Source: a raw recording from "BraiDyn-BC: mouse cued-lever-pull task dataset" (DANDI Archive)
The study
25 water-restricted, head-fixed mice learned over 15 sessions to pull a lever with the right forelimb within 1 s of a tone and hold it for water. The collection was made to relate cortex-wide activity to movement and to behavioural change during learning.

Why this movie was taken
It is a one-minute excerpt of training day 4 (46 of 75 trials rewarded) from male mouse VG1-GC#51 (VGluT1-Cre::Ai162, 114 days old), not chosen for its content. Excitatory neurons express GCaMP6s, imaged wide-field through the intact skull: population calcium, not single cells. Left panel: blue-excited fluorescence. Right panel: blue minus violet dF/F (reduces blood-flow signals; some remain on vessels), relative to each pixel's 25th percentile, -4.1% black to +29.6% white. Olfactory bulbs top, visual cortex bottom, left hemisphere left. 199 frames, 0.3 s apart, each averaging 9 raw frames, so faster events blur; scale not recorded. Missed tones: 3.9, 9.1, 14.7, 20.0 s. Tones with successful pulls: 25.3, 43.1 s; water: 25.5, 43.5 s. Main pulls: 25.5-26.8, 31.2-32.7, 37.2-38.2, 43.4-46.5, 49.8-51.9 s, with brief ones at 27.5, 27.9 and after 54 s. Licks: 0.4-3.8, 4.8-8.7, 16.9-18.3, 24.1-26.6 s, then around later pulls.

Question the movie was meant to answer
Does dorsal cortical activity change around tones, pulls, licking and water, or at other times, and where?

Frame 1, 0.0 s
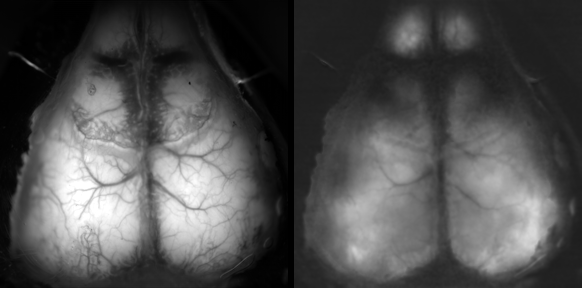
The excitatory neurons of both cortical hemispheres and the olfactory bulbs report their population calcium here through GCaMP6s. Spiking and synaptic drive open calcium channels, and the sensor sums this over many cells and their processes, especially in the upper layers. Its slow decay, over about a second, smooths brief bursts. Sensory areas receive thalamic input, exchange it with frontal and motor areas through long-range axons, and couple across the midline through the callosum. In other work, movement and arousal drive much of this cortex-wide activity. The lever task tests whether the tone, the right-forelimb pull (for which left sensorimotor cortex should matter most), licking and water each recruit distinct areas or one shared state.

At this moment, before the first listed lick and tone, the cortex is already active. Calcium is well above each area's own low level in the olfactory bulbs and along the posterolateral margins, probably lateral visual and neighbouring temporal cortex, more strongly on the right. Central sensorimotor and parietal cortex is moderately raised on both sides, while anterolateral frontal cortex stays low. The broad, bilateral pattern suggests an ongoing internal or behavioural state, perhaps arousal, sniffing or preparation to lick, but one frame cannot separate these. The dark midline and branching lines are sinus and vessels, not silent neurons.

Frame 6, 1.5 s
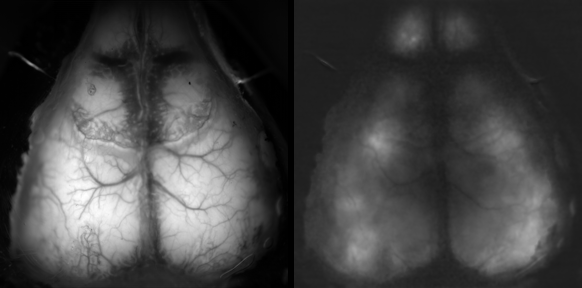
As licking begins (0.4 s), the cortex moves from a broad active state to a more patterned one. Medial and parietal neurons lose calcium steadily over 1.5 s on both sides, along the midline and in the central patches, which fall from about 17% to 4%. The right parietal patch drops from bright to among the darkest parts of that hemisphere. This pace fits reduced firing smoothed by GCaMP6s decay.

Lateral sensorimotor cortex does not share the decline. A compact focus on the left holds steady at about 15% and so stands out as its surroundings fade, with a broader, weaker partner on the right. It lies about where forelimb somatosensory cortex is mapped (2.25 mm lateral and just anterior to bregma; PMC10097678), medial to the mouth area, so paw contact or unlisted forelimb movement is a likelier drive than the tongue alone, though orofacial input cannot be excluded. Posterolateral cortex stays active but dims, as do the olfactory bulbs.

No tone or pull has occurred, so neither explains the change. The medial decline was visible by 0.3 s, so licking may accompany it rather than cause it.

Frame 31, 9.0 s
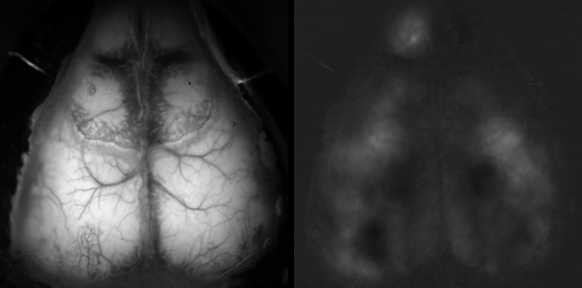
Excitatory activity rises and falls across the cortex in large, mostly bilateral swings, so continued licking does not hold it in one fixed state. By 2.7 s frontal, lateral and posterior neurons are strongly active together. By 3.9 s calcium has collapsed in both visual cortices while frontal and lateral sensorimotor areas stay high. Visual cortex surges again at 5.1 s, most strongly on the right (about 23%), and at 7.5 s on both sides, slightly more on the left (19% against 16%). Each surge lasts under a second.

Paired central patches, probably trunk or hindlimb somatosensory cortex, stay low throughout. The load sensor reads near its session average, so the body is not simply still; local inhibition or a lack of limb loading could keep them quiet. The anterior lateral foci, probably forelimb cortex, persist through both lick bouts but dim from about 17% to 8%, and remain just after licking ends, so they do not follow licking closely.

The visual collapse is already present at the missed 3.9 s tone, so it was not tone-evoked; the 5.1 s surge follows both the tone and resumed licking (4.8 s). The right olfactory bulb falls to its floor while the left stays active, possibly from unequal nasal airflow. The 9.1 s tone has not yet sounded.

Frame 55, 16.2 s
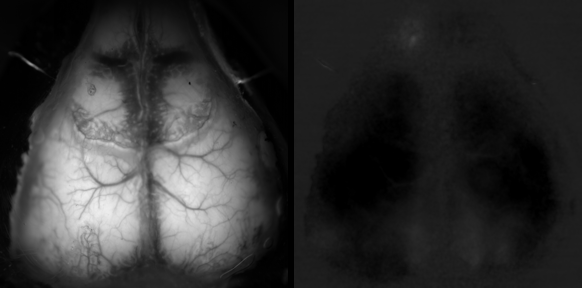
With licking stopped, no pulls and the load sensor at about a third of its average from 12 s, the cortex still alternates between active and quiet states, so much of this activity needs neither recorded action. The anterior lateral foci, probably forelimb cortex, fade between 9.0 and 9.9 s, across the missed 9.1 s tone. Visual cortex then surges on both sides at 10.8 s (about 10%) and is quiet again by 11.4 s, when frontal and lateral neurons on both sides are active instead; whisking, posture or arousal are possible drives. Both olfactory bulbs are active at 12.6 s and near their floor by 15.0 s, perhaps following a change in sniffing.

Frontal calcium is very low from 13.2 to 13.8 s. Lateral somatosensory foci, probably whisker cortex, reappear by 14.4 s, before the missed 14.7 s tone. By 15.0 s left visual cortex has joined them strongly, with a weaker right counterpart. This is just after the tone, but the earlier lateral rise, the mainly visual location and the preceding swings make a simple auditory response doubtful.

By 16.2 s frontal and somatosensory calcium has collapsed on both sides, probably from a shared loss of excitatory drive, though residual blood-flow signal may deepen it.

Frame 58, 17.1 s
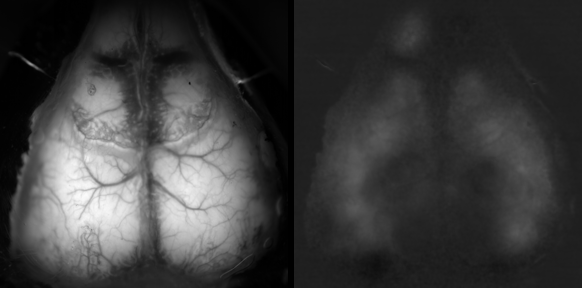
The cortex leaves its quiet state in a fast, bilateral recruitment as licking restarts (16.9 s). Frontal and somatosensory neurons are still near their floor at 16.5 s. By 16.8 s calcium has recovered broadly, leading in lateral somatosensory cortex on both sides, probably face or mouth areas, with weaker frontal patches. By 17.1 s, activity forms a continuous arc from frontal through lateral sensorimotor to posterolateral, probably visual, cortex.

No tone or pull is listed here, so lick preparation, tongue and jaw feedback, or the arousal that starts a bout are likelier drives. Averaging within the 16.8 s frame hides whether activity preceded the first lick. Spread into visual areas suggests a shared state alongside orofacial input.

The paired central patches and medial parietal cortex join little, so recruitment is selective. The left olfactory bulb strengthens while the right stays low, consistent with unequal airflow. Such a quick reversal makes slow blood-flow change an unlikely main cause of the swing.

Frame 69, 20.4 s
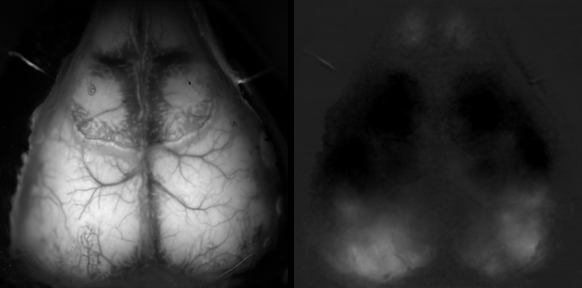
The cortex switches from a lick-related anterior and lateral pattern to a mainly visual one, beginning too early for the tone to explain it. During licking the frontal-to-posterolateral arc strengthens. It persists to 19.2 s, almost a second after the last lick (18.3 s), so GCaMP6s decay may contribute, but its undiminished frontal part suggests continuing drive, perhaps whisking or arousal.

By 19.8 s frontal and lateral somatosensory calcium has fallen on both sides while visual cortex surges, most strongly on the left, and medial parietal areas rise modestly. By 20.4 s the frontal and lateral areas reach their floor; visual cortex dims but stays active. Orofacial drive has probably ended and frontal excitation withdrawn, leaving visual networks relatively active.

The missed 20.0 s tone evokes no clear new focus. Low sensorimotor activity fits the absent pull, but similar troughs occur without tones. The right olfactory bulb, at its floor around 18.3 s, recovers as the left dims, supporting shifting airflow without proving it.

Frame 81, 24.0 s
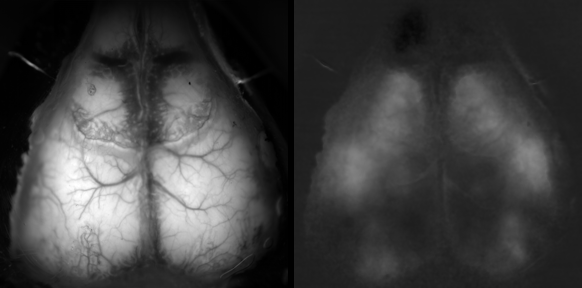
The cortex passes from its visual-dominated state through a quiet interval into another frontal and lateral recruitment as licking returns (24.1 s). From 20.4 to 21.6 s frontal and lateral neurons recover from their floor as visual calcium fades, and by 22.8 s little stands out on either side. This slow settling after the missed 20.0 s tone brings no pull and looks like earlier untriggered swings.

Lateral somatosensory foci, probably face or mouth, strengthen on both sides by 23.4 s, with faint frontal patches, before any listed lick. Arousal, whisking or lick preparation could drive this early rise; tongue feedback cannot. By 24.0 s frontal and lateral areas surge together, though that frame's averaging may include the first licks. Medial parietal cortex stays low and visual cortex joins only weakly. The tone (25.3 s) is still to come, so the cortex is already engaged beforehand.

The left olfactory bulb is now the one at its floor, reversing the earlier asymmetry.

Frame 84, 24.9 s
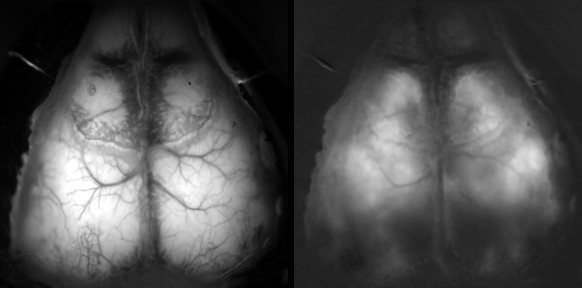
The recruitment that began around lick onset now spreads from face and frontal areas into most of the sensorimotor cortex. Frontal and lateral somatosensory neurons brighten over the first 0.3-0.6 s. The paired central patches, probably trunk and hindlimb cortex and little engaged in earlier lick bouts, then join: the left rises by 24.3-24.6 s and is strong by 24.9 s, while the right follows later and more weakly. Licking alone therefore seems an insufficient drive. Whole-body movement, a postural shift or an unlisted limb movement could add somatosensory feedback, and the left lead would fit right-limb involvement.

Neither the tone (25.3 s) nor the pull (25.5 s) has occurred, so neither caused this rise; preparation to pull is possible, but this single instance cannot show it. Visual and posterior medial cortex stay low, with the visual foci fading, so the state is widespread but selective. The left olfactory bulb recovers from its floor, perhaps as sniffing changes.

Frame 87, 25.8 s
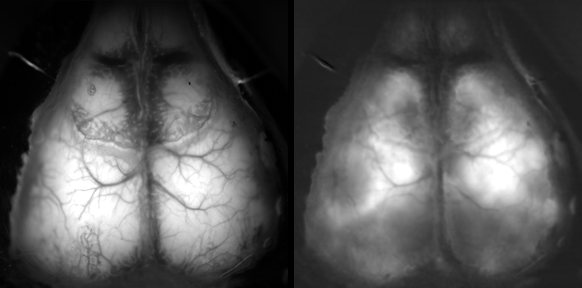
The cortex carries its pre-tone recruitment into the rewarded pull, shifting activity from face toward limb and trunk somatosensory cortex. The right central patch, which lagged at 24.9 s, fills in by 25.2 s, though that frame's averaging may include the 25.3 s tone. Both patches climb to about 28-29%, near the top of the display range, by 25.8 s, after pull and water onset (25.5 s). Limb and trunk feedback, with motor commands relayed from frontal cortex, probably adds to the earlier drive.

The two patches are about equally strong, so the right-forelimb pull does not give a simple left-dominant pattern. Probable forelimb cortex has even begun to ease on the left (26% to 24%) while still rising on the right (25% to 28%). Bracing with both sides of the body or shared arousal is likely. Left lateral, probably face, cortex dims from 25.5 s although licking continues, so licking does not fix its level. Medial frontal patches persist.

Visual cortex rises modestly from its low on both sides by 25.5 s. Tone, pull and water fall within 0.2 s, so this sampling cannot separate their effects.

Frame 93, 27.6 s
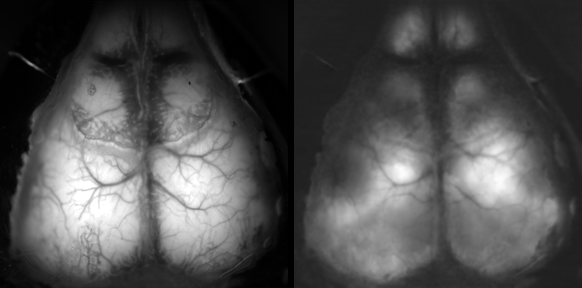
As the rewarded pull proceeds and ends (26.8 s), the cortex withdraws frontal, lateral and left forelimb excitation but keeps limb and trunk areas engaged. Left forelimb cortex, opposite the pulling paw, falls first, from 24% at 25.8 s to 13% by 26.7 s while the lever is still held; the right forelimb area keeps about 20% even at 27.6 s. This may be a response to pull onset that adapts or is inhibited during the hold. Frontal calcium on both sides declines from about 26.4 s, before licking (26.6 s) and the pull have stopped, and anterolateral cortex has lost about three quarters of its signal by 27.6 s. This gradual fall fits waning motor or orofacial drive smoothed by GCaMP6s decay.

The left central patch contracts to a compact core and the broader right one stays strong, with little loss 0.8 s after the pull. Sensor decay alone should have dimmed them more, so paw contact, posture or unlisted movement probably sustains them; the brief 27.5 s pull is too late to explain it.

Both olfactory bulbs continue to strengthen together to 27.6 s, a rise already under way during licking, so a change in sniffing is possible but not simply its return after drinking. Visual cortex also rises by 27.6 s, most clearly on the left, resembling the posterior shift after the earlier lick bout.

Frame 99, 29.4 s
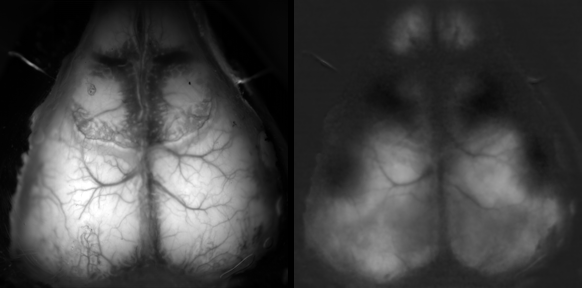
The cortex winds down after the pull into a divided state: face and frontal areas fall silent first, while limb, trunk and visual areas hold on. Anterolateral frontal calcium sinks to its floor on both sides by 29.1-29.4 s. Lateral, probably face, cortex follows, the left being already low and the right darkening only after about 28.5 s. With no licks listed, lost orofacial drive and local inhibition are likely, although residual blood-flow signal could deepen these troughs.

The central patches dim gradually, the right from 27.9 s, while the left core holds to about 28.8 s and then fades. The anterior part of the left patch brightens modestly by 28.2-28.5 s, perhaps from right-paw feedback during the brief 27.5 and 27.9 s pulls. Neither small pull evokes a broad new surge, so the rewarded pull's wider pattern probably also needed licking or arousal. Visual cortex changes little; the olfactory bulbs and medial frontal patches fade.

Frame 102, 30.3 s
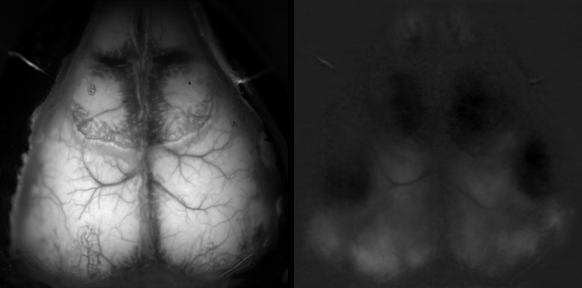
The cortex now loses the limb and trunk activity that had outlasted the pull and enters a general quiet state. The central patches on both sides dim together from 29.4 s, with most of the loss by 30.0 s, and by 30.3 s only faint remnants remain. Such a quick, joint fall fits a shared withdrawal of excitatory drive, with GCaMP6s decay setting much of the pace. It supports the idea that ongoing input, perhaps from posture or paw contact, had sustained these areas until about now. A drop in arousal could also quiet both sides at once.

Visual cortex dims as well but keeps posterior foci, strongest on the left, so the posterior bias of earlier quiet periods returns. The olfactory bulbs fade together, perhaps with weaker sniffing. Frontal troughs extend medially as the last medial frontal activity disappears, and right lateral cortex sinks further.

The next pull begins at 31.2 s, yet no preparatory frontal or forelimb rise is visible 0.9 s beforehand.

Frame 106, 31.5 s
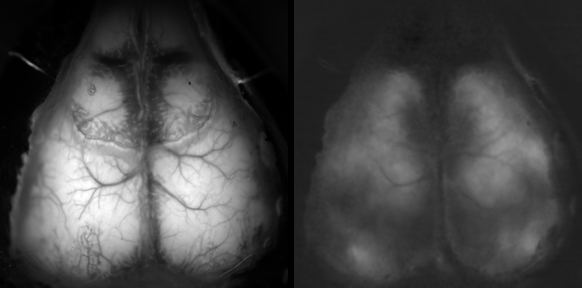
The cortex leaves its quiet state in a fast, bilateral recruitment around an uncued pull, so a tone is not needed to engage these areas. Frontal and lateral neurons are still near their floor at 30.6 s. By 30.9 s anterolateral frontal and lateral, probably face, cortex has risen faintly on both sides, just before the listed pull (31.2 s), while the central limb and trunk patches are at their dimmest. Licking starts at 31.1 s, within that averaging window, so orofacial drive is as plausible as motor preparation, whisking or rising arousal.

The central patches rise by 31.2 s and surge with frontal and lateral cortex by 31.5 s, probably as paw and postural feedback joins motor drive. The right hemisphere is at least as strong as the left, again arguing against a purely contralateral forelimb signal. Medial frontal cortex and a posterior part of lateral somatosensory cortex lag, while visual foci persist throughout. The olfactory bulbs fall to their floor by 30.9 s, so they do not share this activation.

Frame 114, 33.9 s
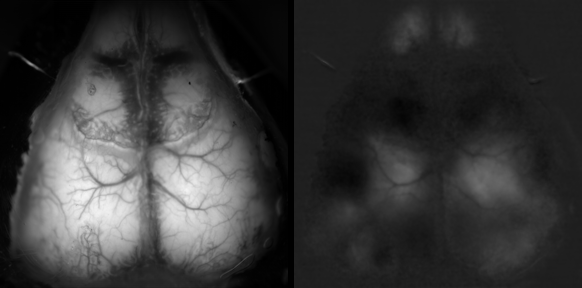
The cortex runs through nearly the same sequence as in the rewarded pull, now without tone or water, so neither is needed to produce it; licking (31.1-32.4 s) does accompany it. Frontal, forelimb and central areas rise together, and frontal neurons stay strongly active through 32.4 s. The paired limb and trunk patches reach about 20% by 32.1-32.4 s and hold that level to 33.0 s, after the pull has ended (32.7 s). The difference is therefore in persistence rather than onset, and fits paw and postural feedback outlasting motor drive. The left patch extends anterolaterally, probably into forelimb cortex, but the right remains at least as strong.

Frontal calcium eases from 32.7 s, then collapses on both sides between 33.0 and 33.6 s, as does left lateral, probably face, cortex. Such a steep fall suggests abrupt loss of excitatory drive, perhaps with local inhibition; residual blood-flow signal may deepen the troughs. The central patches dim but outlast it by about half a second, again suggesting continued limb or postural input.

Visual foci fade during the pull, while both olfactory bulbs rise by 33.0 s, perhaps as sniffing resumes, as after the rewarded pull.

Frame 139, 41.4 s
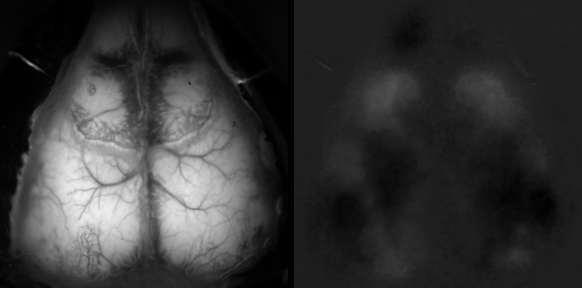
The cortex repeats its pull sequence a third time, so the order in which areas withdraw, frontal before limb, is reproducible without tone or water. The limb and trunk patches are nearly silent by 35.1 s. Anterolateral frontal and lateral, probably face, cortex has by then recovered, weakening by 36.3 s. No licks or pulls occur then and the load sensor is near its lowest, so whisking or arousal is likelier than larger movement.

During the uncued pull (37.2-38.2 s, with licking from 37.1 s), frontal, lateral and central areas are strongly active together at 37.8 s, while much of visual cortex stays low. The bright midline sinus then shows some blood-flow or motion signal. The right central patch is again the stronger.

By 39.0 s frontal excitation has collapsed while central patches, visual cortex and both olfactory bulbs are active, as after earlier pulls. Most activity is gone by 40.2 s.

A compact left lateral focus, probably whisker cortex, then brightens alone at 40.5-40.8 s, with the right joining by 41.1 s. By 41.4 s both frontal areas are active, 1.7 s before the tone, while the central patches are at their floor. This could be anticipation, but similar frontal rises occurred without pulls.

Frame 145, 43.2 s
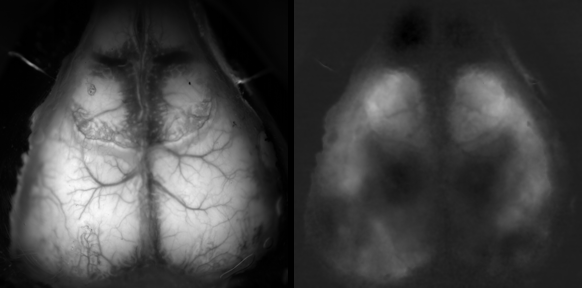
The cortex enters the second successful trial from a modest, steady frontal state that surges around the tone. Frontal excitation changes little from 41.4 to 42.6 s. By 42.0-42.3 s lateral somatosensory foci, probably face or whisker areas, rise on both sides, more broadly on the right, and right frontal activity spreads medially. The left focus is gone by 42.6 s and the right lingers, so this is not a steady ramp of preparation.

By 42.9 s frontal neurons brighten sharply on both sides with right lateral and left visual cortex; most or all of that averaging window precedes the 43.1 s tone. By 43.2 s the left lateral arc has joined, and the tone could have added to this continued rise. The first licks and the pull come only at 43.4 s, so lick or pull preparation, whisking or arousal are all plausible drives of the early rise.

The central limb and trunk patches stay low, unlike before the first rewarded tone, so their early recruitment is not required for success. The left olfactory bulb sinks to its floor again.

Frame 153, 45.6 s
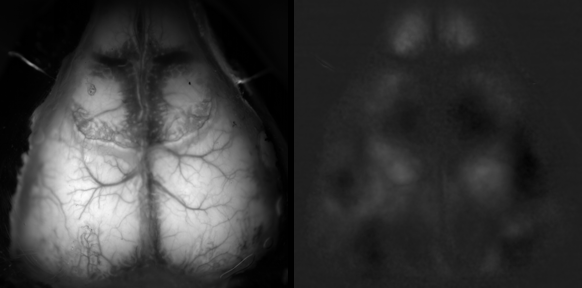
The cortex completes the frontal-to-limb sequence while the lever is still held (pull 43.4-46.5 s), so frontal withdrawal does not require the pull to end. This weakens my earlier link between the frontal fall and waning pull drive; movement onset or a brief arousal surge fits better.

The central limb and trunk patches rise from their floor by 43.5 s, around pull and water onset, and stand out as paired foci by 44.1 s, the right broader. Frontal calcium is already falling then, medially first and deepest, unlike the earlier pulls when medial frontal activity outlasted anterolateral. Lateral, probably face, cortex sinks from 44.7 s, most strongly on the right.

By 45.6 s the central patches persist, the left brightening slightly toward probable forelimb cortex, which fits continuing limb or postural feedback. Both olfactory bulbs rise together from 44.7 s, again perhaps sniffing, but left visual cortex falls, so the posterior shift is not obligatory. The midline sinus signal at 44.1-44.7 s is probably blood flow or motion.

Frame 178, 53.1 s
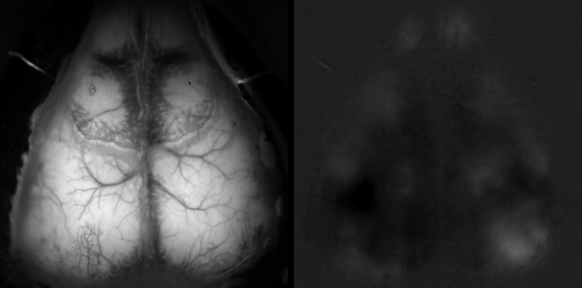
The limb and trunk areas rebuild while the lever is still held and then outlast the pull. Both central patches rise again from 45.9 s, peak at 46.8 s (about 14%), just after pull end (46.5 s), and are strongly active while frontal cortex rises only weakly, so limb areas do not need strong frontal co-activation. Because the rise begins before release, changing load on the paw or a postural shift is a likelier source than release itself, which could add to the peak. The patches are weak by 48.0 s, with frontal and right lateral cortex near their floor.

From 48.6 to 49.5 s, before the uncued pull and its licking (both from 49.8 s), a compact left lateral focus and a left frontal patch are active together, with weak right frontal activity. The load sensor shows almost no body movement, so this may be whisker sensory and motor cortex coupled through long-range axons.

During that pull, frontal and central areas are broadly active at 50.7 s; medial frontal activity is reduced at 51.9 s while the right central patch stays strong. By 53.1 s most activity has gone. Visual activity has switched from left to right, so the posterior bias has no fixed side.

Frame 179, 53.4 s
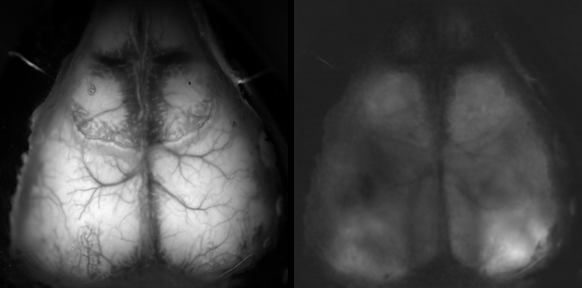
The cortex jumps from near quiet to broad bilateral activation within one 0.3 s step, with no listed tone or pull under way. Frontal neurons brighten on both sides, and visual cortex surges. The right visual focus, already active, becomes the strongest site, and the left, nearly silent at 53.1 s, now joins. Medial parietal and probably retrosplenial cortex also rise, unlike in most earlier recruitments. The central limb and trunk patches do not stand out, and left lateral somatosensory cortex remains the least active part, though less deeply suppressed.

Such a fast, near-synchronous rise suggests a shared drive, such as an arousal surge through thalamic and neuromodulatory inputs, or the start of whisking or an unlisted movement. Preparation for the brief pulls after 54 s is possible. The olfactory bulbs dim slightly instead, and vessels stay dark against brighter tissue, so a uniform illumination change or blood-flow signal is an unlikely main cause.

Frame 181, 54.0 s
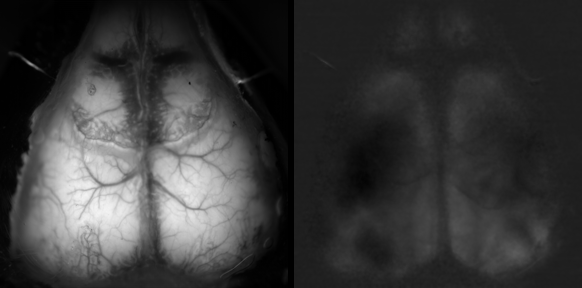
The cortex ends its broad activation almost as abruptly as it began, so this was a transient rather than a lasting active state. At 53.7 s frontal neurons are still strongly active on both sides and medial parietal, probably retrosplenial, areas rise a little further, while visual cortex already dims, most clearly at its right focus. By 54.0 s calcium falls together in frontal, lateral and visual areas, and left lateral somatosensory cortex, which was already sinking, reaches a deep trough.

Retrosplenial cortex and right visual cortex keep modest activity, so the loss is uneven. Shared withdrawal of excitatory drive, perhaps with local inhibition, is likely. So large a drop within 0.3 s outpaces the expected GCaMP6s decay, but the uncorrected blue-excited fluorescence falls as much, so blood-flow correction did not create it, though motion could contribute.

A brief pull and licks begin at 54.1 s, inside the 54.0 s averaging window. The activation therefore peaked about half a second before the pull and was already collapsing as it began. A short preparatory burst remains possible, as does an arousal surge or unlisted movement, but not preparation sustained into the pull.

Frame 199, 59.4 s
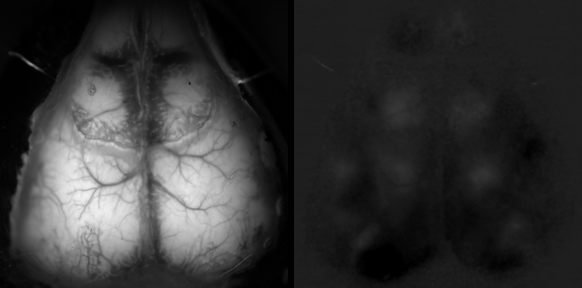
The cortex swings from its collapse into a strong, selective bilateral recruitment, then repeats the frontal-to-limb order in weaker form around two further brief pulls. By 54.6-54.9 s, just after the pull and licks that began at 54.1 s, compact lateral somatosensory foci, probably whisker cortex, are intensely active on both sides together with medial frontal cortex and both olfactory bulbs, while visual cortex is low. This combination fits a whisking and sniffing bout that follows the movement, with sensory and motor areas coupled by long-range axons.

By 55.8 s the right lateral focus has given way to a deep trough, while the left persists weakly. Frontal cortex then rises at 56.4 s and sensorimotor cortex joins by 56.7-57.0 s, during and just after a pull with licking (56.3-56.8 s). At 57.6 s frontal activity has largely gone, leaving paired limb and trunk patches, stronger on the right. These brighten again at 58.5-58.8 s, after the last brief pull (58.1-58.4 s), as paw or postural feedback would predict, and fade by 59.4 s as left visual cortex is near its floor.

Across the minute, activity changes around pulls and licks but also without them, and no tone-specific response can be isolated.

